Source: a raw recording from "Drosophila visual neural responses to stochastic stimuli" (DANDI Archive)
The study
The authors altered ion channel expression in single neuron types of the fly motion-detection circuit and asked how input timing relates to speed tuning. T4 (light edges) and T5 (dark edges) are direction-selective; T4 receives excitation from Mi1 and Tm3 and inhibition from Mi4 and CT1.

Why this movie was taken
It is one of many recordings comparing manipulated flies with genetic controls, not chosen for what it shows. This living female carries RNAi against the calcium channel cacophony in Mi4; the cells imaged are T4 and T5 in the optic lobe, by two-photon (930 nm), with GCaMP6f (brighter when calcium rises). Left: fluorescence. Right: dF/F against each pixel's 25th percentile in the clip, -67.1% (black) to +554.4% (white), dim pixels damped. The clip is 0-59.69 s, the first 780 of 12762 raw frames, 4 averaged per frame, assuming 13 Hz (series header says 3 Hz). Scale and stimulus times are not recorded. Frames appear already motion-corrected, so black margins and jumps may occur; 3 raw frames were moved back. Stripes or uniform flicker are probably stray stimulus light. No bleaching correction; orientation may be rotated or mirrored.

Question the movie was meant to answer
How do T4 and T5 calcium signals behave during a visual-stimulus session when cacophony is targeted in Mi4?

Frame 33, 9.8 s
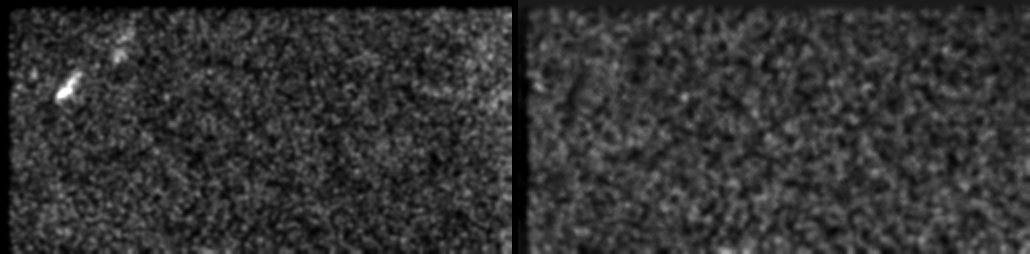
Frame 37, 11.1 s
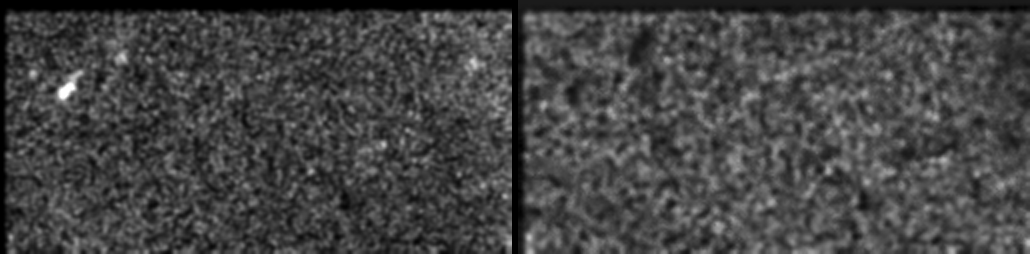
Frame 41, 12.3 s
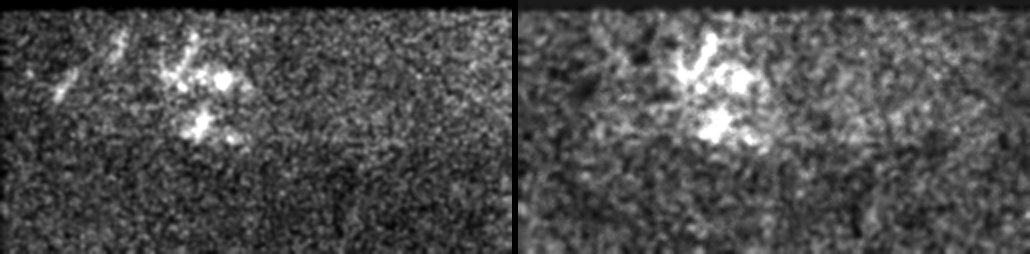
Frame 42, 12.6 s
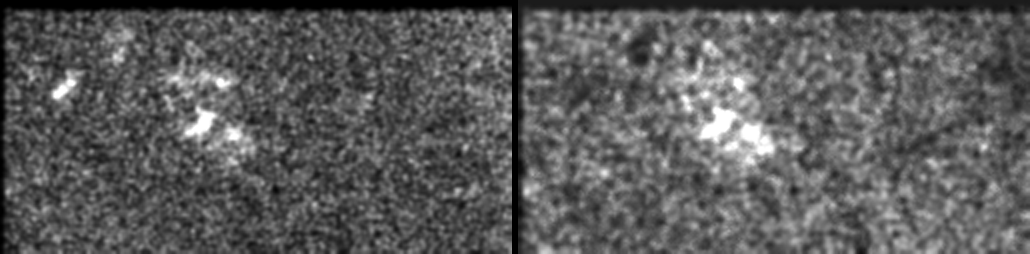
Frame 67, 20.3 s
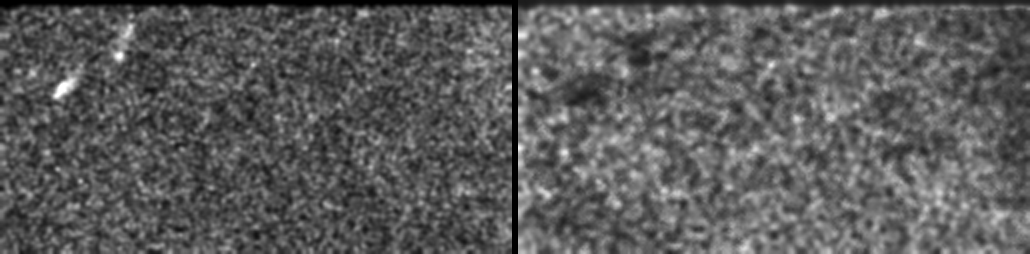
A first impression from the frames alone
Stray light appears to record edge direction: brightening profiles look mirrored and wave delays swap from long to short. Seen: light begins rising near 8.3 s, is steep early (9.2-9.8 s), then slows to a plateau just after wave 1. The next rise begins near 32.3 s, is slow first, and is steepest late (36.3-37.5 s). Waves 1 and 2 start about 3.4 and 2.5 s after their light change begins. Waves 3 and 4 start about 1.2 s after it and at about its start, and light keeps changing after they end. Inference: a light then a dark edge crossed the display one way, then a pair crossed the opposite way, so the same receptive fields were reached late in the first pair and early in the second. This supports opposite edge motion without relying on the neural sweep order alone. It could also recover stimulus timing that the file lacks, though the 13 Hz rate is assumed.

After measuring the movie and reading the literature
Leaked light suggests stimulus edges reversed direction
In one fly recording, light leaking from the display rises and falls in a time-mirrored pattern and the nerve-cell responses sweep back in reverse order, which fits a light and a dark edge moving one way and then the same pair moving the other way.

No stimulus log could be consulted, so edge direction here is an inference, and the leaked-light evidence is clean in one movie only.

T4 and T5 cells lie in retinotopic order, so an edge should sweep activity across them and an edge moving back should reach them in reverse order. The clip holds four such sweeps and a diffuse glow that brightens and darkens with them. The first reader proposed that the glow is display light whose shape shows the edges reversing.

The glow rises at about 8 and 32.3 s and falls at 20.5 and 45 s. The first rise and fall are steep early, the second steep late. An edge crossing an uneven light path should give one profile in each direction, rotated by 180 degrees between directions. All six of six comparisons obey this in the full background, in eight overlapping region and statistic versions and in 40 of 40 bootstraps. The trace mirrors about 29.4 s (rmse .022-.026, against .061-.072 for other centres). The third rise, partly seen, copies the first after 48.65 s.

The neurons agree: two waves run down the image and two run up. The times of waves 1 and 4, and of 2 and 3, add up to about 59.3 s in 11 of 11 filled band pairs, within 0.45 s. That is the glow's 58.8 s plus a plausible double latency.

Evidence against must be counted. Masking the wave times reduces the profile test to 16 of 24, so some of the shape may be out-of-focus calcium, which would also be mirrored; glow and waves are not fully independent. Pixel-block timing could not be paired in the main movie. Among five other flies, reversed sweeps appear in three, including two genetic controls; the other two do not show them, and most of their block-timing tests favour same-direction motion. The glow favours reversal in one of five; two fit a same-direction template better, one is tied and one mixed, all with strong fluorescence or motion in the background.

Averaging, smoothing, contrast and excerpting act alike forward and backward in time, so they cannot create the mirror; the assumed 13 Hz affects seconds only.

The source paper was not readable. Light and dark edges in several directions are an ordinary way to select T4/T5 cells (PMC13211874), and stimulus bleed-through is a known nuisance (PMC7515906). What is left is small: leaked light used as a substitute stimulus log in one recording. Cause of the uneven profile, absolute direction and latency are untested.

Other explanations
1) Full-field ramps: about 2%; alternate profiles differ and calcium sweeps spatially. 2) Same edge direction in all four epochs: about 3%. For: block timing in rec_15983014 and rec_15983056 (for example waves 1-3 in rec_15983056, n 31, rho +.51, difference 23.85 s). Against: the four between-pair fits in the main movie and opposite sweeps in it and 3 of 5 others. 3) Background shape made partly by out-of-focus calcium: likely as a minor part, about 5% as the main cause. For: rise 1 has a second step near 11.7 s as wave 1 starts; masking waves weakens the test to 16/24; calcium sweeping back would itself be time-mirrored, so the glow and the waves are not fully independent. Against: the glow stays high for about 7 s with no wave, its steepest rises (9.9, 36.7 s) lie outside the waves, and the far right bottom also gives 6/6 unmasked. 4) Second pair on an orthogonal axis: about 2%; time reversal and reversal along one image axis argue against. 5) Processing: averaging 4 frames, 1-px smoothing, a fixed monotonic contrast and excerpting apply equally forward and backward and cannot make the mirror; the dF/F panel was not used; frame shifts cause the frame-41 dip only; a wrong rate rescales all times. Excerpting does limit the repeat test to one partial cycle.

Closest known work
Nearest, PMC13211874 (passages opened): T4/T5 recordings always started with ON and OFF edges in four directions (20 deg/s) for automated ROI selection, using response timing. Same kind of stimulus; differs in having a synchronised stimulus and four directions. PMC7515906 (passage opened): bleed-through of stimulus light into two-photon detectors must be filtered; not used as a readout. PMC8371135 (passages opened): stimulus timestamps saved with imaging. PMC5047565 (passages opened): direction maps in T4/T5 terminals, gratings. PMC4299654 (passages opened): stimulus timing in software. PMC5582866 (abstract only): four direction subtypes. Two searches found no paper reading edge direction from leaked light. Left as new: only that use of leaked light, shown in one movie.

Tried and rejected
Against or null: full-clip mirror test gave no separation (.057 vs .054), in retrospect because the third rise folded onto the opening dark period; limited windows fixed it. Wave-masked pair test 16/24. Pairwise profiles in other movies, dim pixels/p10 out of 6: rec_15983043 4/3, rec_15983014 1/1, rec_15983303 3/4, rec_15983056 3/1, rec_15982719 2/3. Template fits, true vs same-direction copies: main left region .050 vs .081, .086 (positive control); rec_15982719 .182 vs .216, .233; rec_15983043 tie .169 vs .170; rec_15983014 .285 vs .309, .309 on the full trace, but on pair-2 no-wave times a copy fits better (.225 vs .232); rec_15983303 .287 vs .250 and rec_15983056 .216 vs .188, both against. Block timing: rec_15983014 1-3 (n 19, rho +.57), 2-3 (n 9, rho +.37), rec_15983056 1-3 (n 31, rho +.51), 2-4 (n 8, rho +.86), rec_15982719 1-4 (n 13, rho +.55), all against; one stricter setting also turned rec_15982719 1-3 against (n 14). Mi4-cac effect not tested; the pattern also occurs in two genetic controls.

